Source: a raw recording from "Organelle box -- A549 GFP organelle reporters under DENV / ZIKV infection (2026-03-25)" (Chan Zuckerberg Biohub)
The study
Live human lung adenocarcinoma cells (A549), each well carrying one GFP-tagged marker (NPM1, H2BC21, ACTB, SLC3A2 or G3BP1), were imaged in 3D every 6 h on a spinning-disk confocal, in two uninfected wells, one Dengue-infected and one Zika-infected.

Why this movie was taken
It is one field of uninfected control well A5, one of 17 uninfected fields with this marker (wells A5 and B5), a baseline for the Dengue (C5) and Zika (D5) fields. Left: GFP-tagged G3BP1, listed as a stress granule marker, as a maximum projection that may not span the cells' whole depth; gamma 0.7, fixed contrast, brightest parts can saturate. Right: label-free phase reconstructed from brightfield, one plane. Scale 0.353 µm per pixel. Only 4 frames, at 0, 6, 12 and 18 h after the first; filming began a few hours after virus was added to the infected wells. Cells can move, divide or detach unseen between frames. No correction for bleaching, drift or focus was added. Fields of one well may overlap and are not independent replicates. Nobody chose the field for what it shows.

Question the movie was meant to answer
Without added virus, how is the G3BP1 signal distributed in the cells, and do it, cell shape or cell number change over 18 h?

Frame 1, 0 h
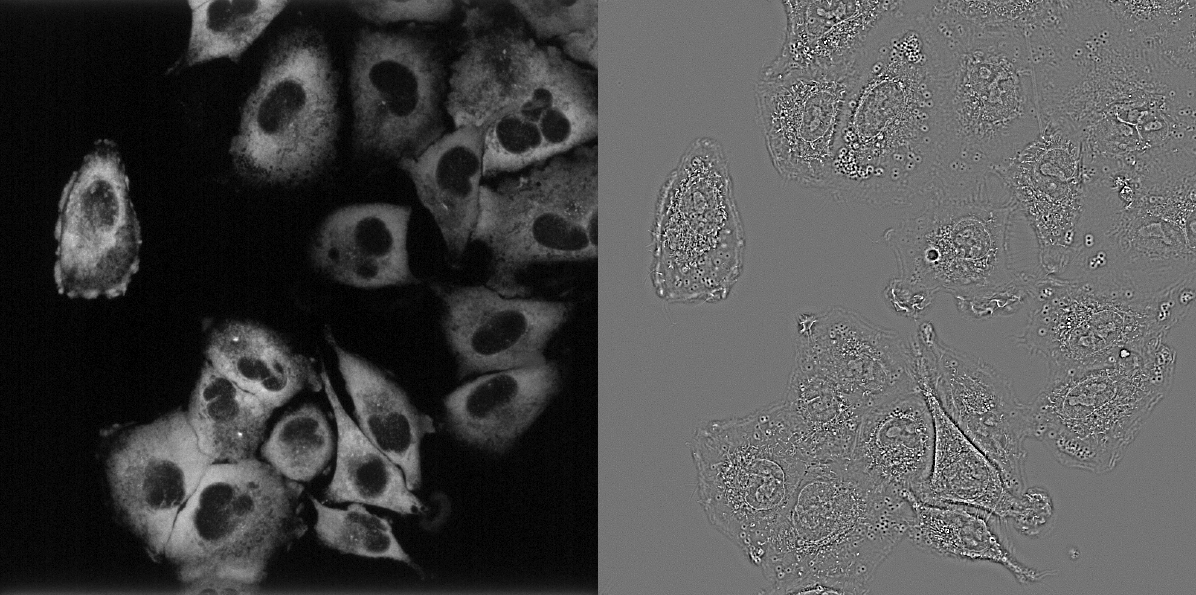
These A549 cells carry GFP-tagged G3BP1, an RNA-binding protein that normally stays dispersed in the cytoplasm. From other work, when translation initiation stalls, untranslated mRNA accumulates and G3BP1 binds it and condenses with it into stress granules; Dengue and Zika viruses can interfere with this response (PMC6613768, PMC10830107). These uninfected cells supply the baseline: how often granules appear without virus, and how cell shape and number drift over 18 h.

Most cells are now in the unstressed pattern, with G3BP1 filling the cytoplasm and largely excluded from the nuclei. Four cells each hold one clear compact focus, brightest in two neighbours of the lower cluster, and one large spread cell has a few fine specks beside its nucleus. These could be small G3BP1 condensates or other aggregates, but such isolated spots do not show a full stress granule response. Several cells have lobed or multiple nuclei, and some smaller G3BP1-poor areas could be micronuclei or vacuoles. At least one cell near the top appears in phase but has no detectable G3BP1 signal, so expression is probably uneven.

The cells are mostly flat and spread, in patches with open space left to occupy; two or three in the lower cluster are narrow and tapered, probably migrating or not yet fully spread. One solitary cell differs: its G3BP1 signal is brighter around the nucleus and along a knobbly edge, perhaps because it is thicker there or its margin is ruffling or retracting.

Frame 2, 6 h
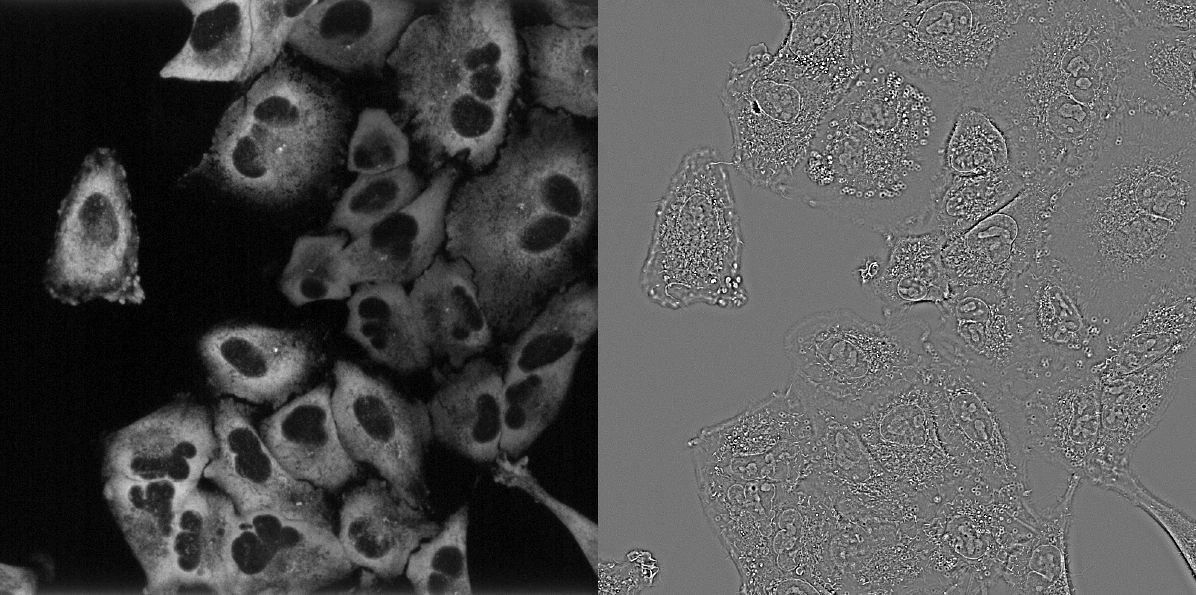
Without virus, these cells still show no stress granule response. G3BP1 remains spread through the cytoplasm and largely excluded from nuclei, so most of it has not condensed. A few cells hold one or two small foci, as at 0 h. Most cells moved too much to say whether these are the same foci.

One cell can be recognised by its peripheral vesicles or droplets, next to the unlabelled cell, and it has gone from one nucleus to two. The single nucleus covered about 210 µm² and the two now cover about 100 µm² each within one undivided cytoplasm. That halving fits a mitosis that split the nucleus without cytokinesis better than a fusion, which should have brought in a second nucleus of its own size; replacement by another cell is still possible. It now has a close pair of foci beside its nuclei, where 0 h showed at most a faint spot.

The population has become denser: cells with a visible nucleus rise from about 20 to 29, and several compact cells occupy former gaps in the centre. Division probably contributed, but migration from outside the field could also add cells, and no mitosis was caught. Lobed or multiple nuclei remain common, which may reflect imperfect divisions. A stretched cell with a long process has appeared at the lower right, consistent with migration.

The solitary cell has barely moved and keeps its knobbly margin, so that edge is persistent, though a thin strand now links it to the unlabelled cell. That neighbour still lacks detectable G3BP1, supporting uneven expression.

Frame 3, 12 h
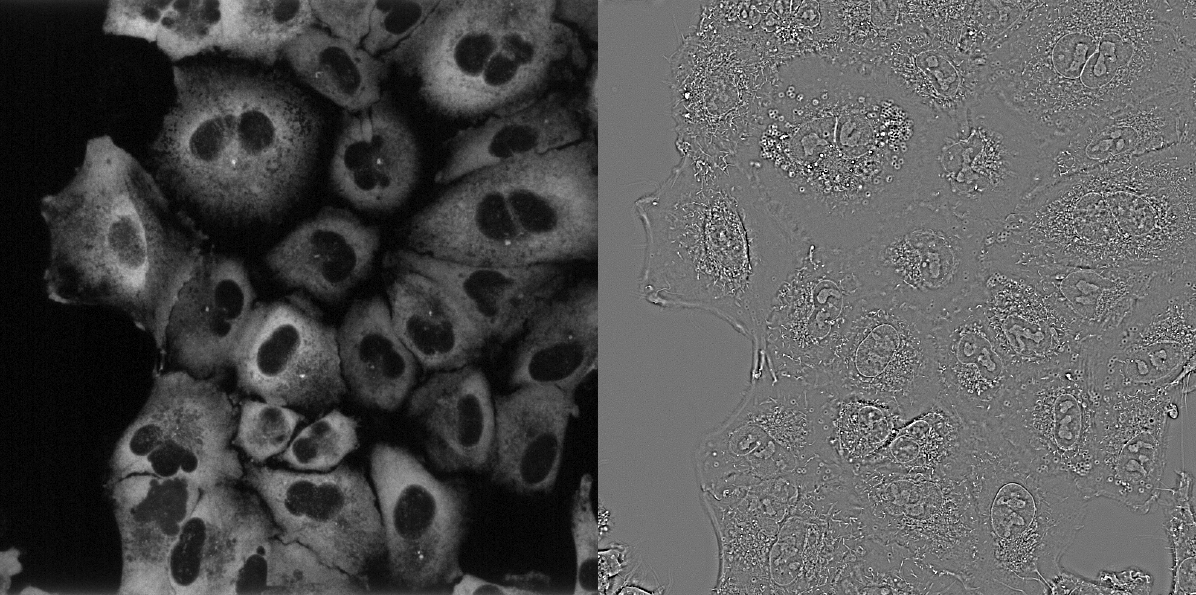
The uninfected cells are still spreading and closing ranks without mounting a stress granule response: G3BP1 stays diffuse in the cytoplasm and low in the nuclei. The formerly solitary cell, recognisable by its perinuclear G3BP1 and less dark nucleus, has lost most of its knobbly outline, flattened from about 1,350 to roughly 2,300 µm² and met its neighbours. Its earlier margin was therefore not a fixed state, and it was probably poorly spread rather than dying.

Two small, compact cells side by side in the lower group are probably recent daughters, though their division went unseen. Cell number otherwise changes little, from 29 to about 31 with a visible nucleus.

More cells now show a conspicuous single focus, often beside the nucleus: about 12 foci stand out strongly against 7 at 6 h, although with fainter ones included the rise is only from 12 to 14. The binucleate cell, whose phase-visible vesicles or droplets leave G3BP1-poor holes, has one compact focus near the cleft between its nuclei where it had a close pair at 6 h, and the bright central cell keeps a single focus across both times. Recurring single foci, some in the hollow of a kidney-shaped or lobed nucleus, suggest a stable aggregate or centrosome-associated structure more than acute stress granules, but G3BP1 alone cannot decide. The cell near the top without detectable G3BP1 appears to persist.

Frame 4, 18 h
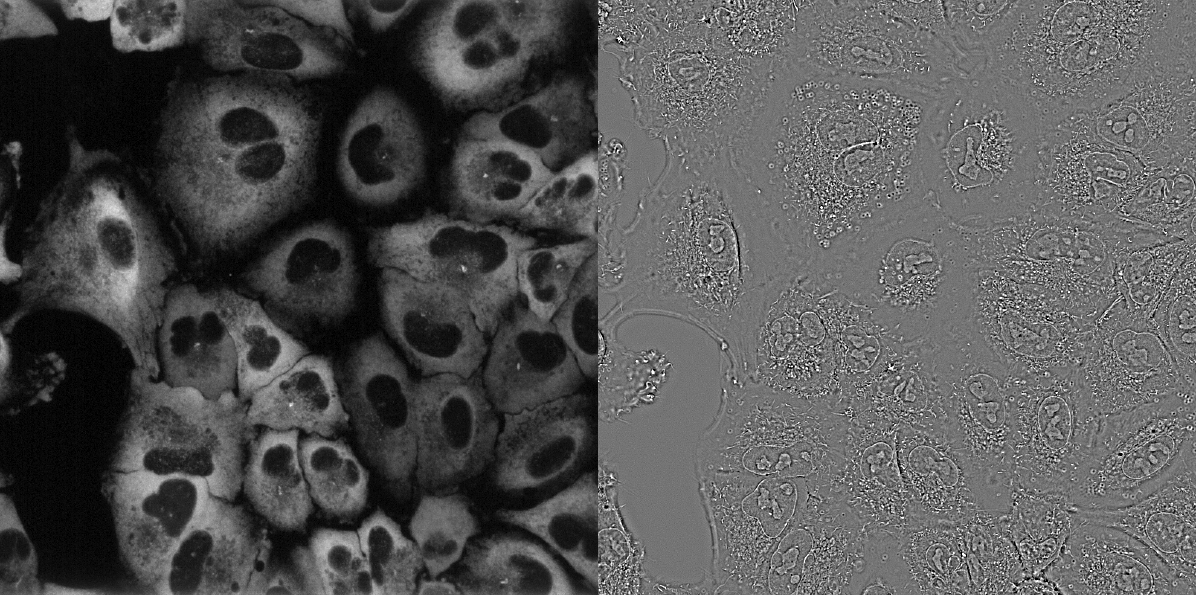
The uninfected population is still growing and packing, with no stress granule response at 18 h: G3BP1 remains diffuse in the cytoplasm and low in nuclei, while cells with a visible nucleus reach about 35. The bright central cell with one oval nucleus has been replaced by two smaller, similarly bright neighbours, most simply its daughters, although mitosis fell between frames. One holds a single focus like the one seen before, so the structure may have been inherited or formed anew.

The compact pair below has enlarged, from about 300–350 to 500–570 µm² each, and its nuclei now exclude G3BP1 more clearly, which supports the earlier reading of young daughters re-spreading after division. More small cells crowd the lower edge and the right side. Cells have also entered the open gap at the left: one meets the once-solitary cell, and another, only partly in view, has a knobbly margin like the one that cell had when it stood alone, which suggests that such edges go with incomplete spreading.

The large binucleate cell's vesicles have spread outward, its two nuclei have enlarged, and its focus is fainter, weakening the case for a stable aggregate. Foci in neighbouring cells stay sharp, so a general loss of focus is unlikely, though this one could have moved out of the imaged depth. The unlabelled cell near the top persists. Growth, crowding and isolated foci therefore belong to this field's baseline.

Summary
G3BP1 is an RNA-binding protein. From other work, it stays dispersed in unstressed cytoplasm and condenses with untranslated mRNA into stress granules when translation initiation stalls (PMC10830107). In these uninfected A549 cells it stayed diffuse in the cytoplasm and low in nuclei at all four times, with only isolated foci.

The population changed more than the marker. At 0 h, patches of cells left open space. By 6 h compact cells occupied central gaps and a vesicle-rich cell had gone from one nucleus to two; by 12 h the solitary cell had lost its knobbly edge, spread and met its neighbours. A compact pair at 12 h had enlarged by 18 h, and two smaller cells had replaced a bright cell; both pairs fit recent division, although no mitosis was caught. By 18 h the field was crowded, apart from a gap at the left that new cells, one of them knobbly-edged, had begun to enter. Throughout, one cell near the top lacked detectable G3BP1, so expression is uneven.

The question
Largely answered for this field at the four times sampled. G3BP1 was diffuse, cytoplasmic and nucleus-poor in all four frames, and no cell showed the many granules of a full stress response. Clear foci numbered about 7, 12, 14 and 16, roughly in step with cell number. Two other uninfected fields, one from each well, gave similarly sparse foci (7 rising to 17, and 6 to 32), whereas the same count rose from 13 to about 200 in one Zika-well field and from 10 to 125 in one Dengue-well field, where some cells filled with granules. The absence here is therefore not a failure to detect them. Shape changed clearly, above all in the solitary cell between 6 and 12 h. Cells with a visible nucleus, counted by eye and including those cut by the edges, went from about 20 to 29, 31 and 35, and the G3BP1-positive area rose from 38 to 60% of the field, through an unknown mix of division and migration. Almost nothing saturates and the typical signal stays within about 6%, so bleaching is not evident. Six-hour gaps could hide transient granules. One field cannot represent the well, and a few fields from single infected wells cannot establish a virus effect.

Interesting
1. The vesicle-rich cell beside the unlabelled one has one nucleus of about 210 µm² at 0 h; a cell in that place with the same vesicles has two of about 100 µm² each at 6 h, which then enlarge and stay together in one cytoplasm to 18 h. It probably divided its nucleus without completing cytokinesis, which could also help explain the many lobed nuclei. Identity is fairly likely and the halving argues against fusion; replacement is possible. Imaging every 5–10 minutes with DNA and membrane labels would test this.

2. Single G3BP1 foci often lie beside the nucleus, some in its hollow side. They could be small condensates, tag aggregates or centrosome-associated material. Their presence is fairly certain, their identity is not. Staining for pericentrin, TIA1 and polyA RNA, with cycloheximide to dissolve stress granules, would help separate these. Even abundant G3BP1 granules need such tests: A549 cells given double-stranded RNA form RNase L-dependent G3BP1 bodies rather than stress granules (PMC10830107).

3. The once-solitary cell kept brighter perinuclear G3BP1 after spreading (0–18 h). This may be simple thickness or local enrichment, perhaps near endoplasmic reticulum; I am unsure. Full-depth stacks normalised to a free cytoplasmic fluorophore, plus an ER marker, would tell.

